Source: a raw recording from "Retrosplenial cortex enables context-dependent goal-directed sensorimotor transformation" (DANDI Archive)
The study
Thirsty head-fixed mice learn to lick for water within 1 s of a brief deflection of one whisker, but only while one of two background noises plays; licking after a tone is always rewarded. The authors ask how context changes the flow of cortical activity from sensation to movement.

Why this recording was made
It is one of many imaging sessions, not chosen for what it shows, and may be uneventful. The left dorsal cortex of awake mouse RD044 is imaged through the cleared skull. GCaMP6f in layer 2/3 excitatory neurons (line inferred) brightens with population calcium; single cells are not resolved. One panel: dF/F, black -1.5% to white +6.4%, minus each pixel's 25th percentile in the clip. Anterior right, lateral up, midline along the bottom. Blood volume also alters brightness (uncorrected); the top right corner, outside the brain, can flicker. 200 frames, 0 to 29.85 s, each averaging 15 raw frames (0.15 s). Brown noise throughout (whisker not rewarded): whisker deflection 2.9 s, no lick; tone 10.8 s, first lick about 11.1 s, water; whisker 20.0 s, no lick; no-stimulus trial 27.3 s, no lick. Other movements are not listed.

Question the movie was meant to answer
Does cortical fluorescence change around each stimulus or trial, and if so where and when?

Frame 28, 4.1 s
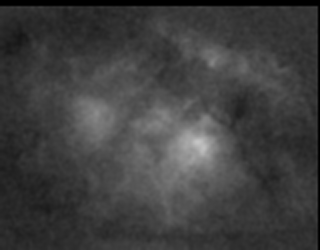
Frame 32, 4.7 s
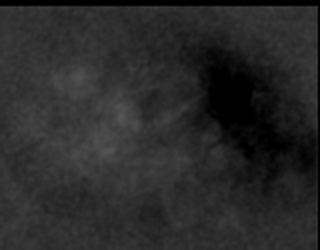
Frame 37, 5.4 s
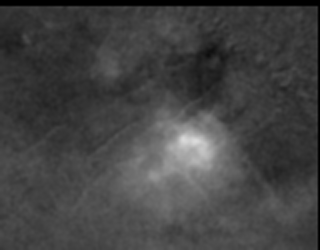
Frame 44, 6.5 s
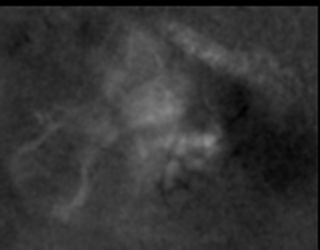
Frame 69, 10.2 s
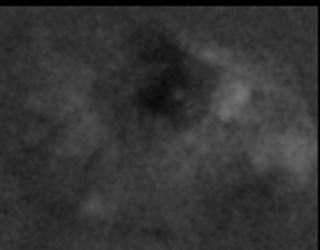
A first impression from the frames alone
Orofacial/anterolateral motor pairing repeatedly precedes the medial burst by under about 1.3 s. The notes treat the orofacial-frontal pair and the medial focus as two separate patterns. In order, pair events near 1.1, 3.0-3.3, 8.7-8.9, 10.2, 18.0-18.6 and 27.5 s are each followed by medial or central sensorimotor activity, near 1.5, 3.9, 9.0-9.3, 10.9, 18.8-19.5 and 28.2 s. This happens in whisker, tone, blank and between-stimulus periods. A repeated face-then-body movement or a frontal-to-medial cortical sequence could produce it, so the surge around the lick may be a large version of a spontaneous sequence. Medial bursts are frequent and some (24.3, 26.4 s) lack a clear leading pair, so chance order is a real alternative.

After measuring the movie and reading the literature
Face-then-body cortical sequence not shown beyond chance
In one 30-second movie, six brief joint brightenings of face and frontal cortex were each followed within a second by a rise nearer the midline, but 83% of arbitrary moments are too, and a similar lag seen after removing the shared signal also appears in a mouse with no calcium sensor, so a real face-then-body sequence is not established.

No behaviour video, whole session or haemodynamic correction was available, so the proposed cause, a face-then-body movement or a cortical sequence, is untested. The one refutation test that could be run, GFP mice, came out against the claim.

The ingredients are real. Orofacial cortex and anterolateral motor cortex brighten together at 6 of 6 listed times. My first circle missed the 10.2 s event; an anterior orofacial circle shows it. A medial focus flares separately, and a medial rise follows each of the six by 0.15-0.75 s.

That order is nearly guaranteed. The medial site rises 22 times in 30 s, so 83% of arbitrary frames are followed by a rise within 1.35 s, and 6 of 6 listed events are preceded by one as well. Pair peaks found without looking at the outcome are followed at the null rate (0.82 against 0.83), and medial brightness does not increase after them (-0.06 z, p = 0.53), wherever the orofacial circle is placed. Only 32% of medial rises have a pair beforehand. The six hand-picked events do show an increase (p = 0.03, or 0.08 with a stricter null), as selection by eye would favour. In the single lick, the medial surge outpaces both pair members.

One result argues the other way. With the global signal removed, medial activity lags the pair by about 0.9-1.05 s here. Four per cent of random region pairs do as well, 12% on the simpler measure. The effect is borderline in two of three other GCaMP movies and absent in RD055; it weakens with circle placement in this clip and in RD041. The same lag is at least as strong in one GFP movie with all four circles, and in four events of the other. Blood volume or movement can thus produce such a lag. Power is limited: an injected 2% burst was recovered in 40% of runs, so a real sequence is not excluded.

A by-product: a stripe at the lateral edge flashes within one frame of a medial rise on 10 of 11 occasions, stable across settings. Whisker and retrosplenial rises coincide above chance too; ALM rises do not. I infer accompanying movement; stray light is possible.

Frame averaging and percentile subtraction cannot create a lag this long. The source passages analyse early evoked activity and zero-lag correlations; the nearest paper opened, PMC12871110, already reports recurring somatosensory-motor motifs. Verdict: the events exist, precedence does not exceed chance in raw data, and the cause cannot be decided. 'Not real' here means not shown as a specific sequence.

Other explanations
(1) Movement sequence, about 20%: a face movement precedes a body or limb movement and cortex follows. For: 10 of 11 edge-stripe flashes fall within one frame of a medial rise, and the lag after global removal. Against: no video; the stripe also goes with whisker S1 and retrosplenial rises; it does not recur in the other movies at that geometry (1 flash in RD044's other session, 0 in four); stray light possible. (2) Intrinsic frontal-to-medial cortical sequence, about 8%: same evidence for; against: not separable from (1), absent in RD055, lag in GFP. (3) Haemodynamic or regression artefact makes the lag, about 12%: for: GFP 16214413 p < 0.01 with four of four circles, and 4 events in the other GFP movie; regression selects moments when MED, whisker and retrosplenial sites are low together. Against: single medial bursts are focal and rise 2-5% within one or two frames, and random region pairs seldom give as large a lag (3-4%), so regression alone is not sufficient.

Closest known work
Nearest: PMC12871110 (opened, passages): motif discovery on resting widefield data with spontaneous forepaw movements; repeating motifs up to 1 s, including a propagating somatosensory-motor sequence. Same kind of claim, with behaviour tracking and separate train/test data. What would be new here is only the particular order orofacial-ALM then medial, which is not established. PMC13313688 (opened, passages): same dataset; evoked flow towards orofacial cortex and zero-lag correlations. PMC8285666 (opened, passages): stimulus-locked wS1-wS2-wM1-wM2-ALM sequence; delay activity largely correlated with movements. PMC11136495 (opened, passages): spontaneous behavioural motifs aligned with cortex-wide two-photon activity. PMC12119086 (opened, passages): GFP signals at locomotion onset comparable to sensor signals, which supports the GFP caution. PMC9671502: search abstract only.

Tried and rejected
Raw cross-correlation: peak at zero lag (0.39), asymmetry p = 0.30. Event hit rates at three thresholds and two windows, scored against MED rises and MED peaks: none exceeds shifts, though hit tests have little power. Lag maps: pair activity spreads widely at 0 to +0.3 s, no travelling focus at MED. Shorter high-pass: p = 0.48. Global regression: positive, kept as evidence for, limited by GFP. My first statement that 10.2 s was not a clear pair was wrong: it depended on circle placement and is corrected. Stripe brightness changes correlate weakly with MED (0.23) and not after global removal (0.04), so the stripe link rests on event coincidence. PROCESSING: averaging 15 raw frames (0.15 s) blurs order below about 0.15 s but cannot create a 0.5-1 s lag; percentile subtraction shifts each pixel by a constant and cannot change order; the lack of haemodynamic correction can create lags; a 30-s excerpt limits power; my global regression may contribute.

